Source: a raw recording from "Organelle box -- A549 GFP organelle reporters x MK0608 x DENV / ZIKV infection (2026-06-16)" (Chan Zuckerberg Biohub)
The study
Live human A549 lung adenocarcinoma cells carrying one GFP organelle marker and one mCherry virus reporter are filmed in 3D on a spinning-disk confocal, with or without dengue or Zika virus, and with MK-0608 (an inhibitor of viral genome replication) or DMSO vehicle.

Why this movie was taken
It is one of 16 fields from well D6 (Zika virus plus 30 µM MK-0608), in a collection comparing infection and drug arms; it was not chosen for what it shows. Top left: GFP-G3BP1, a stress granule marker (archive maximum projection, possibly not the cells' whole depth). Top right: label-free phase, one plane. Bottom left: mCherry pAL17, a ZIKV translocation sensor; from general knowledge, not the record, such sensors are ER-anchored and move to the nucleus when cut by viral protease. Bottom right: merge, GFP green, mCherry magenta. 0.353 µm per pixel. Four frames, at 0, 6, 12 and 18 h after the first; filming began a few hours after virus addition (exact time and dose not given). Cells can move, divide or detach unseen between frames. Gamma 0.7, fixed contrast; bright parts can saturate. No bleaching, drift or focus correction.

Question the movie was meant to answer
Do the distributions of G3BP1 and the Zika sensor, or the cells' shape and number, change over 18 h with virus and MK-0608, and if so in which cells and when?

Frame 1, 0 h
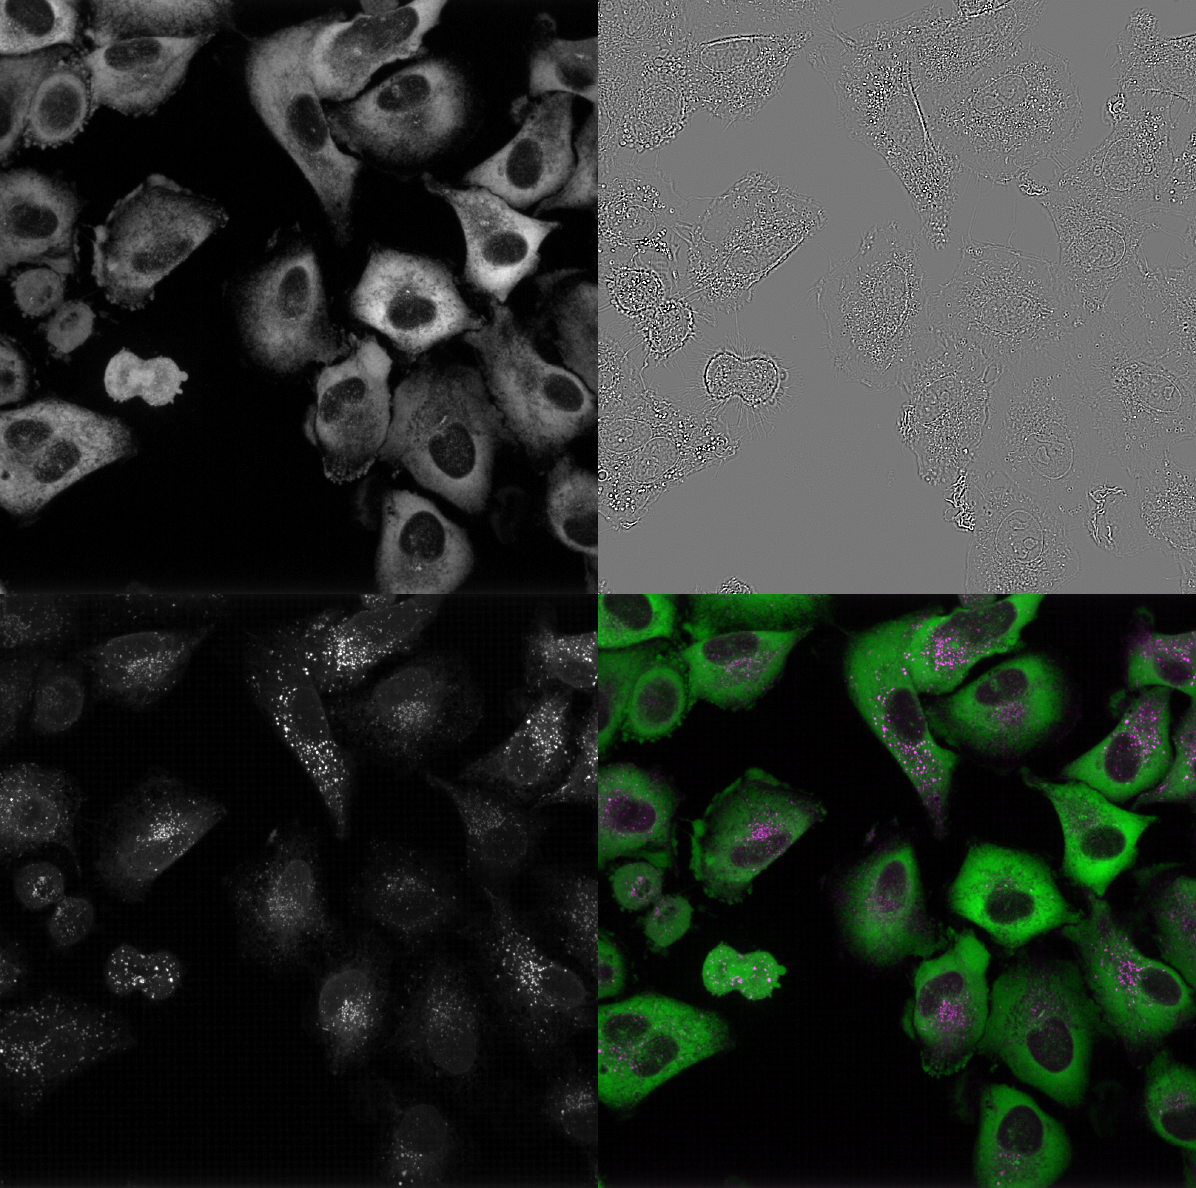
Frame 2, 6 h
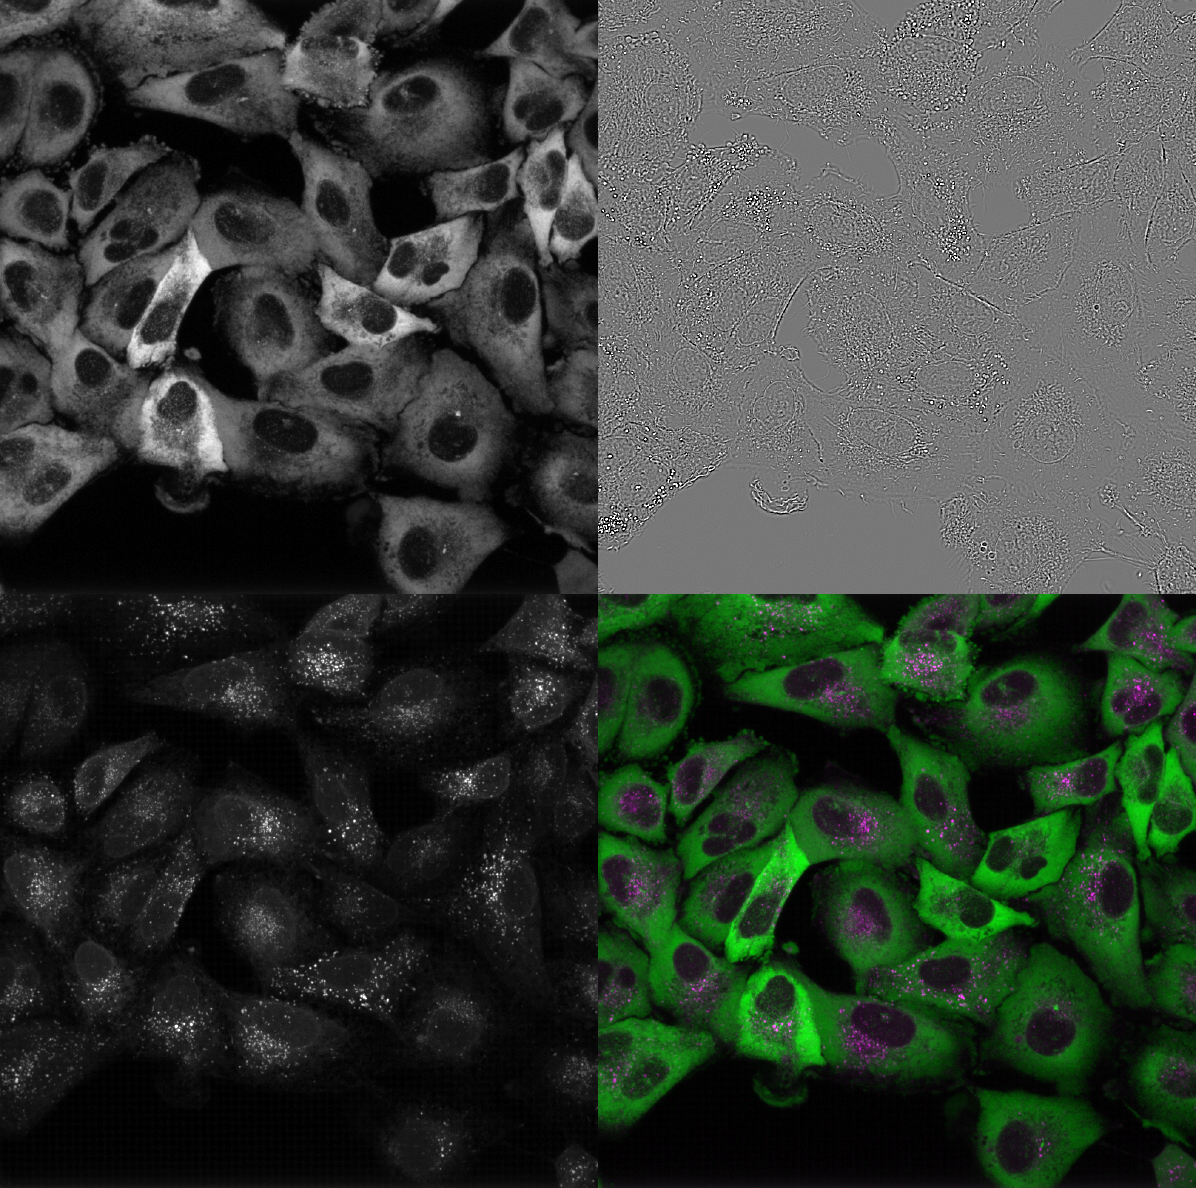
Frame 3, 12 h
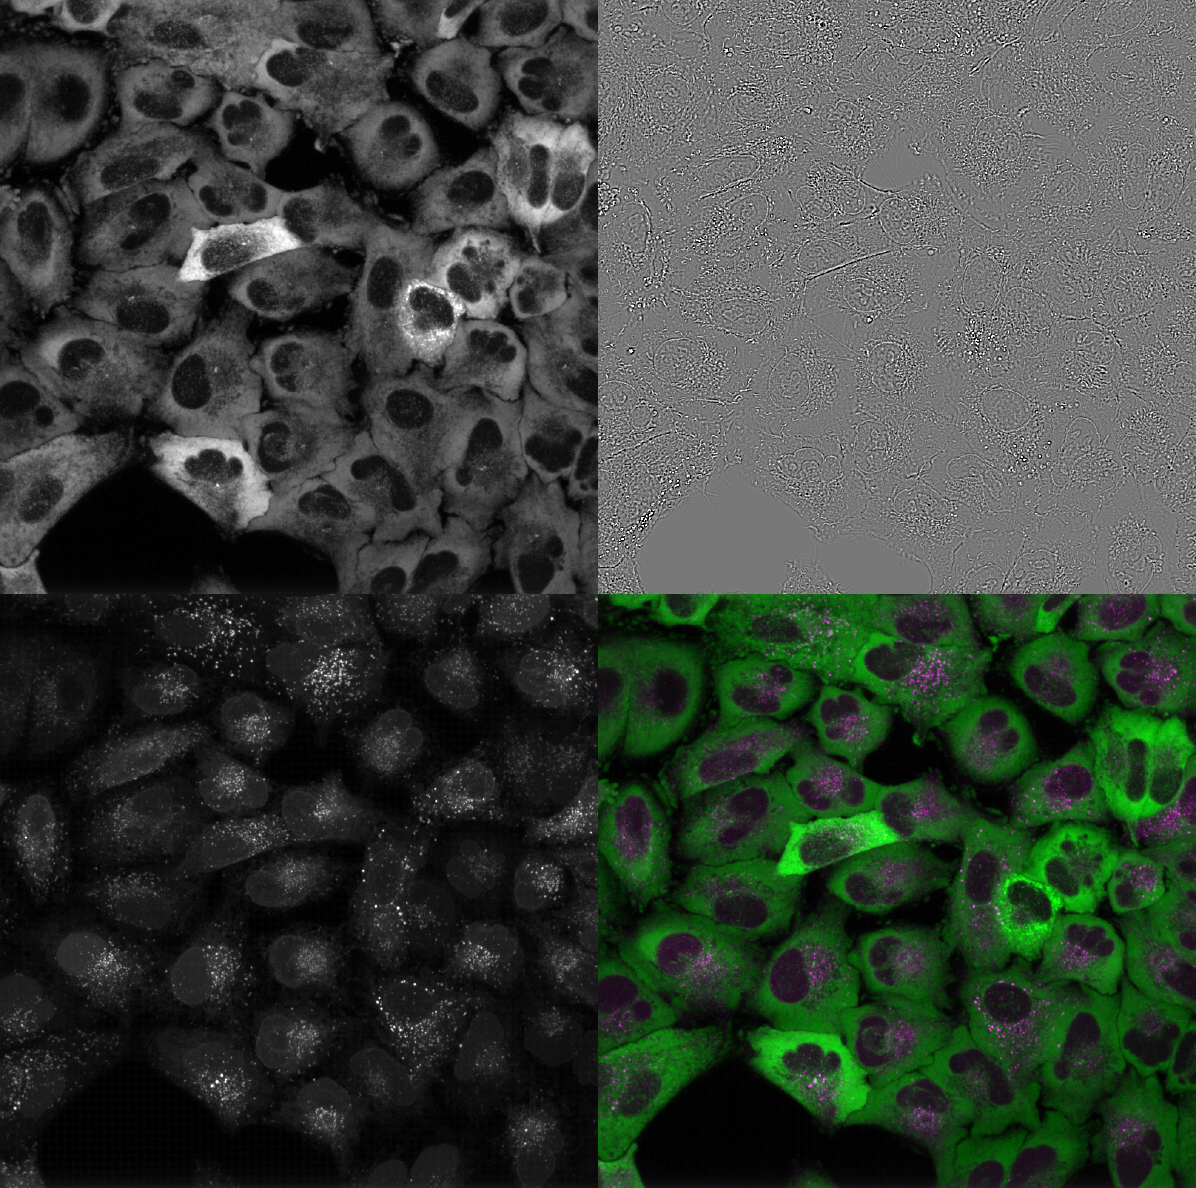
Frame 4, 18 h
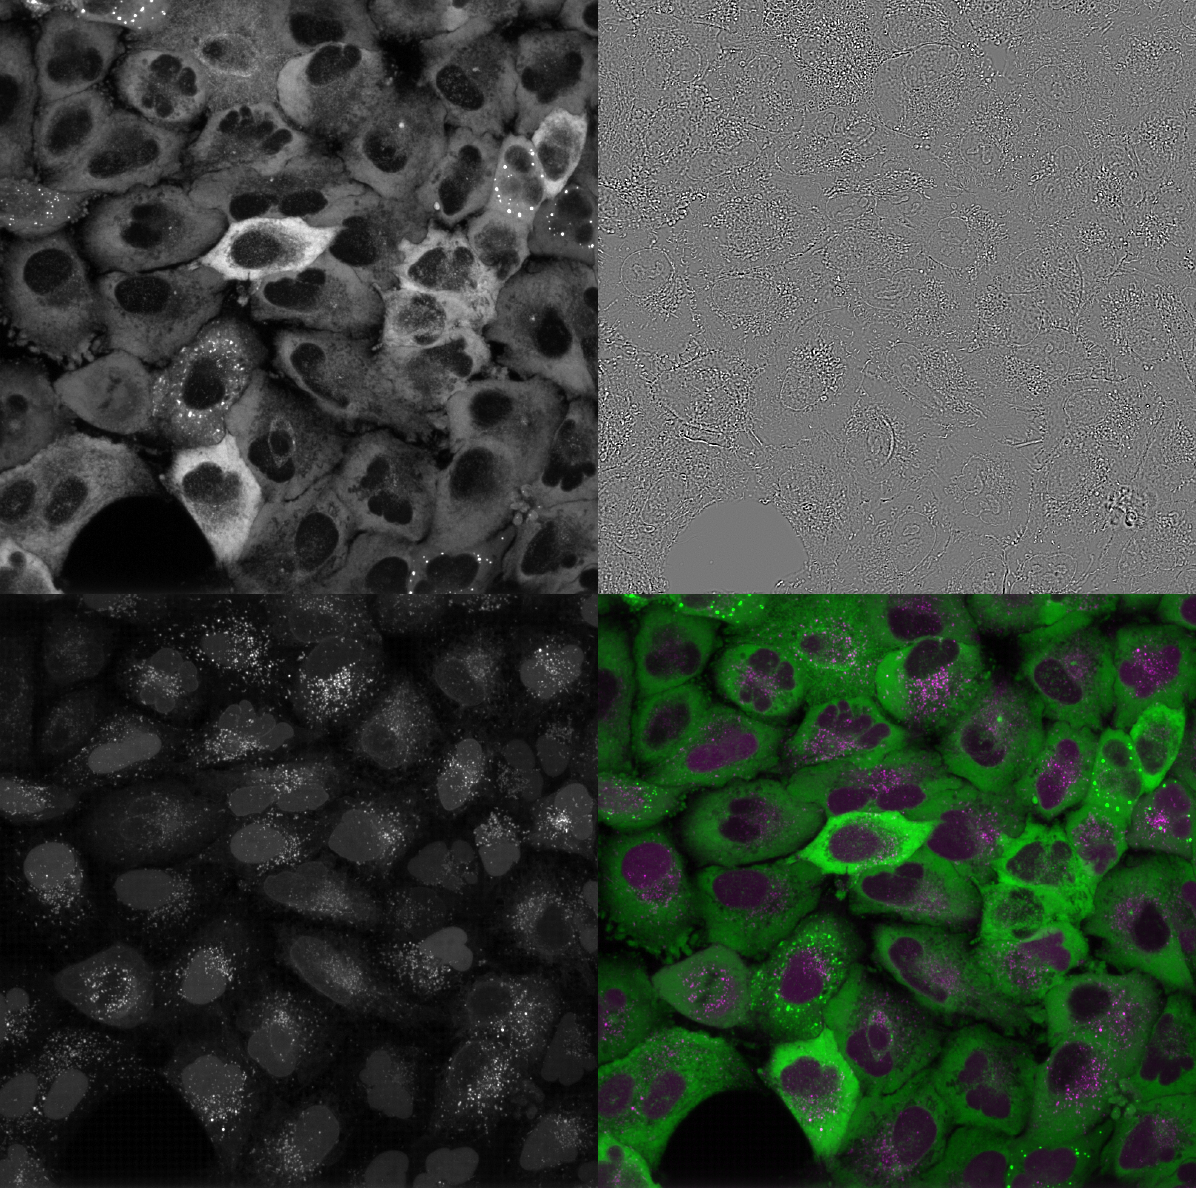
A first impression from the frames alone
Sensor release may precede stress granules in one probable cell. At 18 h this cell has many G3BP1 granules around a sensor-filled nucleus. At 12 h a cell in the same place, with a similarly large nucleus, has diffuse G3BP1, and its nucleus already appears to hold some sensor. If it is the same cell, protease activity came first and granules followed within six hours. That would favour granules as a later stage over permanent suppression in the many sensor-positive, granule-free cells. Identity rests on position and nuclear size only.

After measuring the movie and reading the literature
Zika sensor may enter nuclei before granules
One probable Zika-exposed cell had slightly raised nuclear signal from a viral-protease sensor six hours before G3BP1 granules were seen in it, and some cells in sister movies show the same order more clearly, but others do not and the sensor did not predict which cells would form granules.

What failed comes first. Nuclear sensor at 12 h did not predict granules at 18 h: 3 of 7 hand-linked granule formers were raised, against 19 of 73 other granule-free nuclei (p = 0.39). Six-hour sampling cannot order events inside a gap, and nothing here tests PKR, RNase L or translation.

The observation itself holds. At 18 h a large-nucleus cell above the gap carries 37 strong G3BP1 spots; the nucleus 12 px away at 12 h has five, at the same overall G3BP1 level. The next candidate is 83 px away and the neighbours keep their places, so I accept one cell at about 95%. Its nuclear-to-cytoplasmic sensor ratio goes from 1.97 to 3.47. Only 2.4% of uninfected nuclei reach 1.97, yet a cruder disc measure puts the 12 h value within the uninfected spread. Sensor had probably begun to enter, and kept entering as granules formed.

Sister movies give clearer and contrary cases. Two D6_10 cells were sensor-filled by both measures and smooth at 12 h, granular at 18 h. Three vehicle-well cells did the same, but I chose them as sensor-positive. Against this, D6_10 c and D6_2 e were near baseline before granules, D6_2 d is raised by only one measure (1.05 by the other), and both C6_0 cells caught automatically at onset were at baseline. Across segmented ZIKV nuclei at 12 and 18 h, 18 of 21 granular ones were sensor-positive while 78 sensor-positive ones had no granules; this is a snapshot pattern, with incomplete granule detection and repeated cells.

Could processing produce it? GFP is a maximum projection that may miss depth, so granules outside the imaged range at 12 h are possible; rounding also brightens a projected cell. It does not easily explain 5 to 37 spots at constant local level, or their near absence in uninfected fields. The mCherry projection is not stated, so signal above or below a nucleus could raise its ratio modestly, which matters for the target at 12 h. Gamma was inverted before measuring; saturation near the target is 0.14%.

My inference is that viral protein builds up first and condensation follows in some cells. Bulk A549 data, with eIF2α phosphorylation after 12 h and peaking at 24 h, agree. But active suppression by Zika is documented, and delayed escape would look identical. The foci may also be RNase L bodies, which form without PKR. What remains new is small: both readouts in the same living cells. Sampling every 5-10 minutes would decide.

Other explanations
1. Detection lag: sensor and granules start together and the cumulative sensor is simply seen earlier, or both fall in one 6 h gap. For: four cells at baseline one frame before granules (D6_10 c, D6_2 e, two in C6_0). Against: D6_10 b and three C6_0 cells are sensor-filled and granule-free at 12 h. About 35%.
2. No link: many cells have nuclear sensor at 12 h and a few form granules independently. For: 3 of 7 versus 19 of 73, p = 0.39. Against: granules are essentially confined to ZIKV wells, and most granular cells are sensor-positive; seven cells give little power. About 15%.
3. Different cells at 12 and 18 h: 12 px shift versus 83 px to the next nucleus, neighbours kept. About 5%.
4. Target's 12 h sensor is baseline variation. For: disc measure and absolute level within the uninfected spread. Against: mask ratio exceeds 97.6% of uninfected nuclei. About 35% for this cell.
5. Foci are RNase L-dependent bodies, not stress granules. For: PMC10830107 says wild-type A549 make only these in response to dsRNA. Against: the same paper counts p-eIF2α-positive stress granules in ZIKV-infected A549; genotype for that panel unclear in the passages read. Focus size (median 1.25, 90th percentile 4.2 µm2) cannot decide. About 35%, compatible with any ordering. PKR loss would not remove these bodies.
6. Drug or light toxicity: no comparable granules in uninfected +MK-0608 or DMSO fields, one movie each. Under 5%.
7. Projection: see full report.

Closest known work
Nearest: PMC10653888 (opened, passages). A549 with ZIKV or DENV4: PKR-dependent eIF2α phosphorylation comes after 12 h and peaks at 24 h, after infectious particles are made. Same: late stress response after viral protein production. Differs: bulk or flow assays, no G3BP1 movie. Left as new: only the joint live view of protease sensor and G3BP1 in the same cells, at 6 h spacing.
Also opened in passages:
- PMC10830107: 10% of ZIKV-infected A549 cells have stress granules at 24 h, nearly all p-eIF2α-positive; defines RNase L bodies. Fixed cells.
- PMC6613768: Huh7, 1-25% of ZIKV-infected cells have granules at 24 h, by marker. Fixed.
- PMC5531678: ZIKV suppresses arsenite-induced granules in Vero and U2OS at 24 h. Fixed.
- PMC9640912, PMC12336820: ER-anchored protease reporters in live DENV infection, nuclear entry from about 8 or 12 h, rising. No stress granule passage found.
- PMC13497286: live G3BP1-GFP kinetics for MHV and SFV every 10 min; not a flavivirus, no protease sensor.
- PMC8177694: RNase L and dengue; no granule timing in passages read.
Abstract only: PMC8857493, PMC7307175. Hou et al. 2017 was seen only as cited in PMC6613768.
No paper found follows both readouts in one living flavivirus-infected cell; the search covered open PubMed Central titles and abstracts only.

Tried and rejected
A loose spot threshold called nearly every cell positive, uninfected included, and was replaced. The first nuclear mask picked up gaps between cells and was filtered. Three links at the main movie's left, right and bottom edges were not centred on one nucleus and were dropped, before the prediction test. C6_0 (267,308), classed granule-free at 12 h, already had a granule cluster and was dropped. The bright coarse-textured cell at (430,310) at 12 h has low sensor (1.16, later 1.22), no clear discrete granules and 1.2% saturated pixels; not counted, but if it is granular it speaks against the order. Two-former rank test in D6: p = 0.09, not significant. Prediction test with 7 formers: p = 0.39. Searches ran out.

